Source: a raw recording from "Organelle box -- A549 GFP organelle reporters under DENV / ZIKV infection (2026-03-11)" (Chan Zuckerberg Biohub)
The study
Live human A549 lung adenocarcinoma cells, each well carrying one GFP-tagged organelle marker, were imaged in 3D every 6 h on a spinning-disk confocal: two uninfected replicate wells, one Dengue-virus and one Zika-virus condition. Filming began a few hours after virus was added to the infected wells; no dose is given.

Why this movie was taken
It is one uninfected control field (well B4) from a collection comparing organelle markers with and without infection; with this marker there are 17 uninfected, 9 Dengue and 9 Zika fields. It was not chosen for what it shows and may be uneventful. Left: GFP-tagged RPL36, a ribosome marker, as a maximum projection that may not span the whole cell depth, reduced in size, gamma 0.7, brightest parts may saturate. Right: label-free phase, one plane, same field. 0.353 µm per pixel. Only 4 frames, at 0, 6, 12 and 18 h after the first, so cells can move, divide or detach unseen between them. Contrast is fixed across the set; bleaching, drift and focus are uncorrected. Fields of one well may overlap and are not independent replicates.

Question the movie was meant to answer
Without virus, how do the distribution and brightness of the RPL36 signal, and the cells' shape and number, compare across the four time points?

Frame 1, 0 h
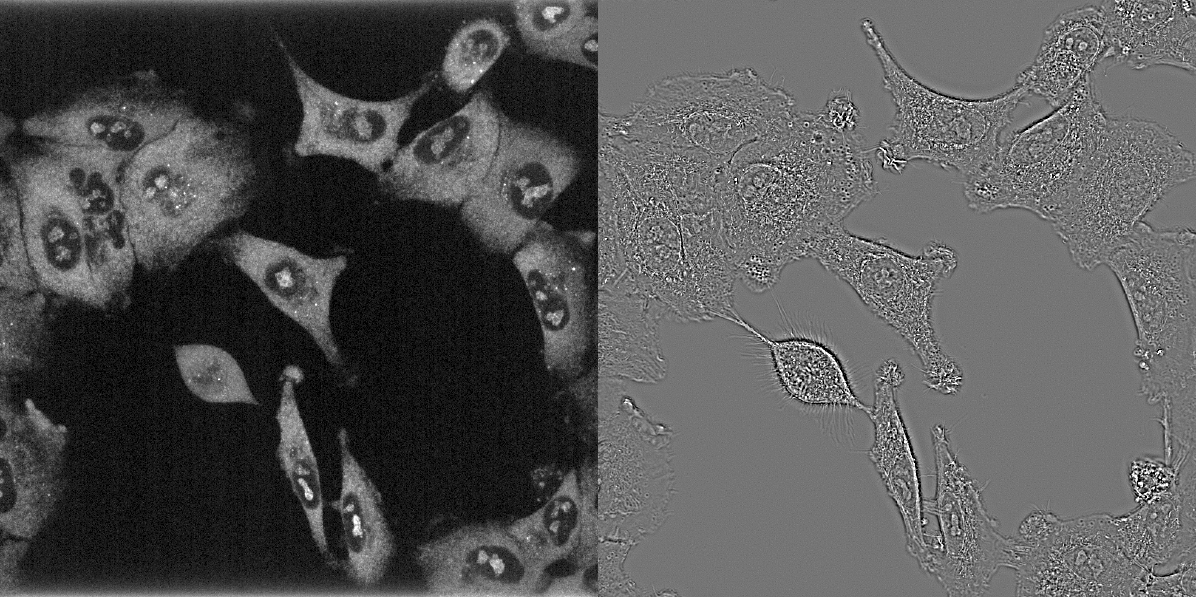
These A549 cells are building and using ribosomes, and GFP-tagged RPL36 marks both pools. RPL36 is a protein of the large (60S) subunit. From other work, it is made in the cytoplasm, imported into the nucleus and assembled with rRNA in the nucleolus, and the pre-60S particles are then exported to translate. Flaviviruses such as Dengue and Zika depend on host ribosomes at the ER, so this uninfected well shows how the pool behaves over 18 h of ordinary growth.

At the start the pattern fits active ribosome production: RPL36 fills the cytoplasm and concentrates in one to several irregular nucleoli per nucleus, while the nucleoplasm stays dark. Prompt export would keep it dark, and so would breakdown of unused protein: HeLa cells make more ribosomal protein than they assemble and destroy the surplus in the nucleus (PMC1885954). Nucleolar signal is therefore not a direct measure of output. Nucleoli look brightest in two slender cells, though cell thickness could contribute. Small perinuclear puncta may be lysosomes holding tagged protein or autofluorescent material; the marker alone cannot say.

The culture is subconfluent, with spread epithelial islands and polarised cells at open edges. One island cell has deeply lobed nuclear material in two groups split by a thin strip of cytoplasm, with a nearly detached round body: probably two misshapen nuclei, from a recent or faulty division. Its broad outer neighbour shows one clear nucleus and, beside it under granular cytoplasm, a dimmer patch holding a nucleolus-like body, perhaps a second nucleus. A compact spindle-shaped cell, fringed by retraction fibres, lacks clear nucleoli, and its nuclear area holds about half the cytoplasmic signal, against a fifth or less in its neighbours. It has pulled in its margins and may be entering mitosis, but one frame cannot establish that and its thickness could blur the nucleus.

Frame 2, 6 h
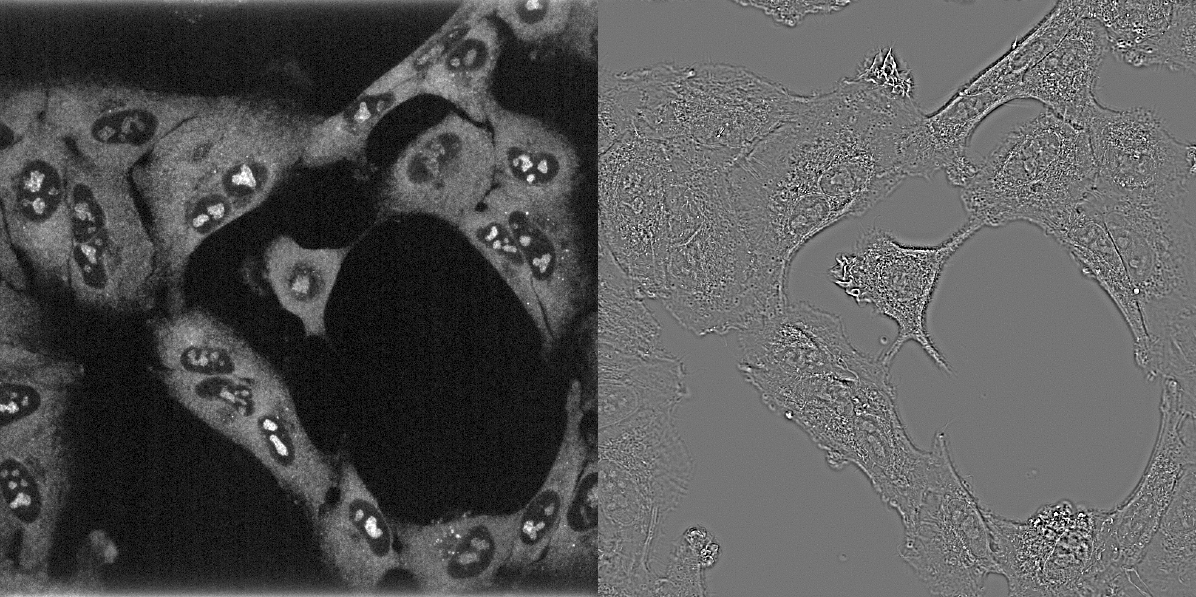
The culture stays biosynthetically active and is closing into a more connected sheet: cell-free area falls from about 44% to 36% of the field. As cells spread, cytoplasmic RPL36 dims by roughly 15–25% while the signal summed over the field hardly changes, which fits a similar ribosome pool laid out over more area. Nucleoli stand out more in most cells that can be followed, partly because the cytoplasm dimmed and partly because several nucleoli brightened. More 60S assembly, more RPL36 held in nucleoli, or a change in the depth captured would each give this.

The compact spindle cell is gone, and two nuclei, one of them lobed, lie side by side on its site. Both slender neighbours are still recognisable further along, so the extra nucleus is best explained by division of the spindle cell, although an unseen arrival is not excluded. Beside the large gap another new pair has a different origin: one nucleus keeps its nucleolar pattern and the other lies in a separate cell across a clear border, so a neighbour probably moved in.

The island cell with lobed nuclear material now has two smoother nuclei with brighter nucleoli and no cell border between them, as if the lobes had rounded out. The broad outer cell clearly shows two nuclei in one cytoplasm; the dim patch beside its nucleus at 0 h may have been the second, so a new division is not needed.

Cells have joined into a strand around a gap whose smooth, concave margins suggest cortical tension, probably from actomyosin. The central cell keeps its nucleolus and has rebuilt its protrusions, with ruffling on one side.

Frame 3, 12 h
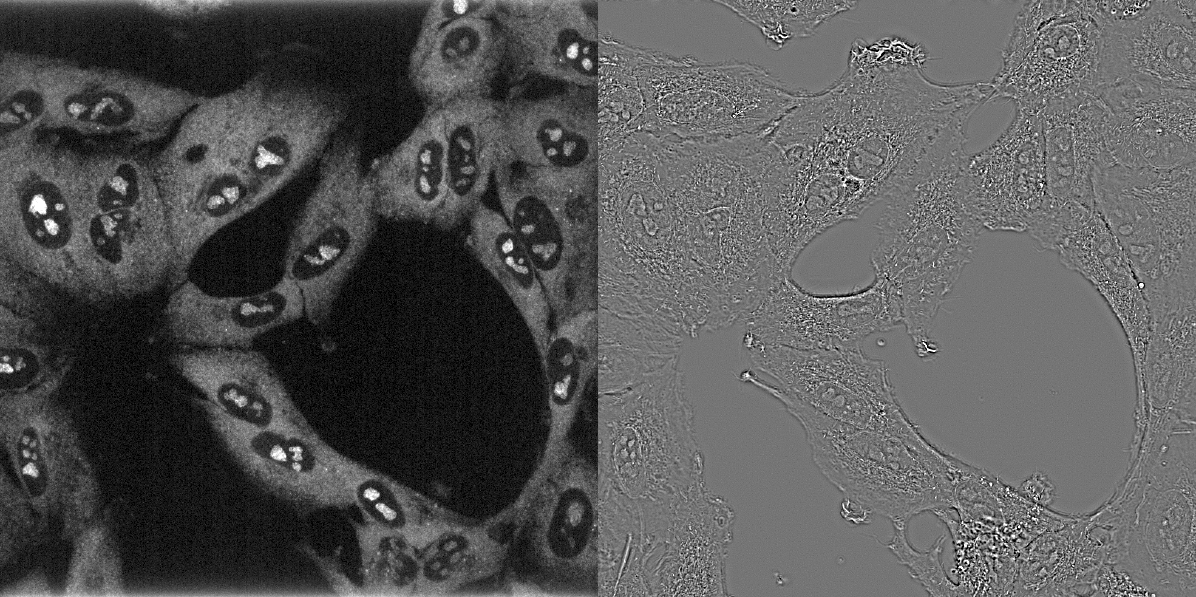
The culture keeps growing and bridging its gaps, with cell-free area falling from about 36% to 28%. RPL36 stays divided between bright nucleoli and an evenly filled cytoplasm, which dims by about another 10% as cells spread. Some nucleoli brighten further, most clearly in the large-nucleus island cell, so nucleolar and cytoplasmic signals move apart rather than fading together.

The clearest probable division is in the broad cell above the large gap. At 6 h its nucleus had dim, dispersed nucleoli and a blurred outline; now two narrow, parallel nuclei lie there with a thin boundary between them. Mitosis stops rRNA synthesis and disassembles nucleoli in other work (PMC3347620), so the earlier cell was probably nearing division, although mitosis itself fell between frames. Both nuclei contain compact nucleoli, suggesting ribosome assembly has resumed.

The lone central cell is replaced by two joined, spread cells that link the islands and enclose a small gap. They could be its daughters, but the strand cell has left its place, and the upper of the two trails a long tail back toward that site. The number of nuclei in this neighbourhood can be explained without a division, so migration is the simpler reading. The large gap remains open, its margin still smooth and probably tensed by actomyosin. Two neighbouring island cells, the formerly lobed one and the broad outer one, still show paired nuclei without a cell border, which favours binucleation.

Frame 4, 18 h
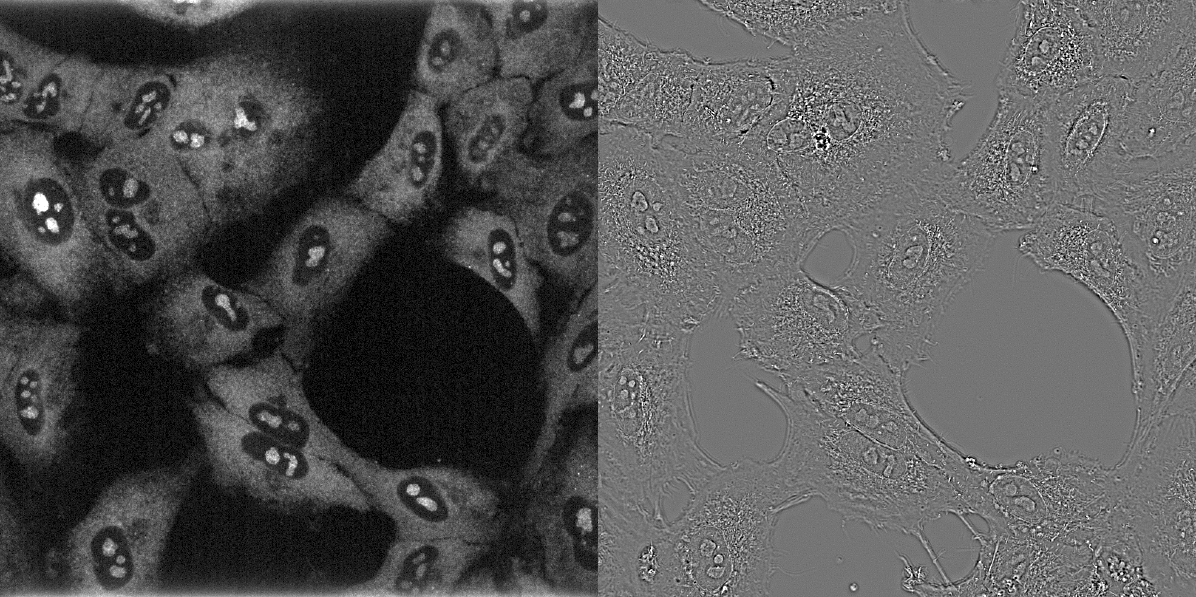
Spreading and migration dominate this interval: the field holds about as many nuclei as before, yet cell-free area falls from about 28% to 20%. The small gap shrinks from roughly 540 to 170 µm² and the large one by about a fifth, as cells extend thin sheets whose lower front advances some 16 µm. RPL36 is faint in these thin margins, probably because little ribosome-filled cytoplasm is captured there.

The parallel pair above the large gap has moved apart, each nucleus in its own cell, strengthening the case for division. The formerly lobed island cell still keeps its two nuclei in one cytoplasm, further favouring binucleation. Its broad outer neighbour also keeps two nuclei, which retain their distinctive nucleolar shapes as the cell spreads outward. The large-nucleus cell beside them keeps its nucleoli too, so these cells probably stayed in interphase.

RPL36 keeps its nucleolar and cytoplasmic distribution across all four time points. The cytoplasm dims by about another 10%, bringing the fall since 0 h to roughly 30%, while signal summed over the field is almost unchanged. That fits a similar ribosome pool spread through a larger, flatter cell area better than ribosome loss, though bleaching offset by new synthesis could look the same. Fewer bright perinuclear puncta are detectable now; clearance, focus or bleaching could each explain that.

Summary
Uninfected A549 cells keep producing ribosomes while they proliferate, spread and close gaps. In other work, RPL36 enters the nucleus, joins pre-60S particles in nucleoli and leaves with them for the cytoplasm, while surplus ribosomal protein is degraded in the nucleus (PMC1885954). Together these explain the bright nucleoli, dark nucleoplasm and filled cytoplasm seen here throughout.

At 0 h the cells form separate islands with polarised or spindle-shaped cells between them. By 6 h nuclei are more numerous, nucleoli stand out more strongly, a retracted spindle cell has given way to two adjacent nuclei, and cells have joined around a smooth-edged gap whose margin is probably under actomyosin tension. By 12 h a cell whose nucleoli were dim and dispersed at 6 h is replaced by two narrow nuclei, and spread cells bridge the islands. By 18 h those two nuclei lie well apart in separate cells, supporting division. Cell-free area falls steadily from about 44% to 20%. No definite mitotic figure is caught, so division, migration and nuclei hidden at 0 h probably all contributed to the rise in nuclei.

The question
Mostly for this field. The distribution is answered clearly: all four frames show RPL36 in nucleoli and cytoplasm, excluded from most of the nucleoplasm. Brightness changes in two ways. Cytoplasmic signal falls at every step, by roughly 30% over 18 h, while the signal summed over the field stays nearly flat; three other uninfected fields from two wells also dim in the cytoplasm as cells cover more area. Spreading is the simplest cause, with captured depth, focus and bleaching not excluded. Nucleoli stand out more from 6 h and some brighten to 12 h. Bright perinuclear puncta become fewer, here and in those other fields. Cells go from islands with isolated spindle and polarised shapes (0 h) to a flatter, connected network (12–18 h). Nuclei number about 21–23, then 25–26 at the later times; binucleate cells and movement across the field edge make nuclei a poor cell count. One field cannot represent the well.

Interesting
First, two neighbouring island cells appear binucleate from 6 to 18 h, and probably already at 0 h: one had lobed nuclear material in two groups that later formed two smooth nuclei, the other a dim second patch beside its clear nucleus. Failed cytokinesis before filming is possible. I am fairly confident of binucleation and unsure of its cause. A membrane marker, a histone reporter and imaging every 5–10 min would test it.

Second, RPL36 might report nucleolar disassembly around mitosis: dim, dispersed nucleoli at 6 h preceded a probable division, and the spindle cell without clear nucleoli at 0 h preceded two nuclei on its site. My confidence is moderate for the first case and a little lower for the second. Two nuclei near the lower edge at 12 h also have dim nucleoli, but at least one lies under a coarse, refractile mass, so they are weak evidence. A cell-cycle reporter with fibrillarin would test it.

Third, nucleolar contrast rose after 0 h while the cytoplasm dimmed. Uniform bleaching alone would not brighten nucleoli, so assembly or nucleolar retention might increase as cells spread, or nucleoli may simply be sampled better. My confidence is low. Full-depth volume measurements and nascent-rRNA labelling with 5-ethynyluridine would separate these.

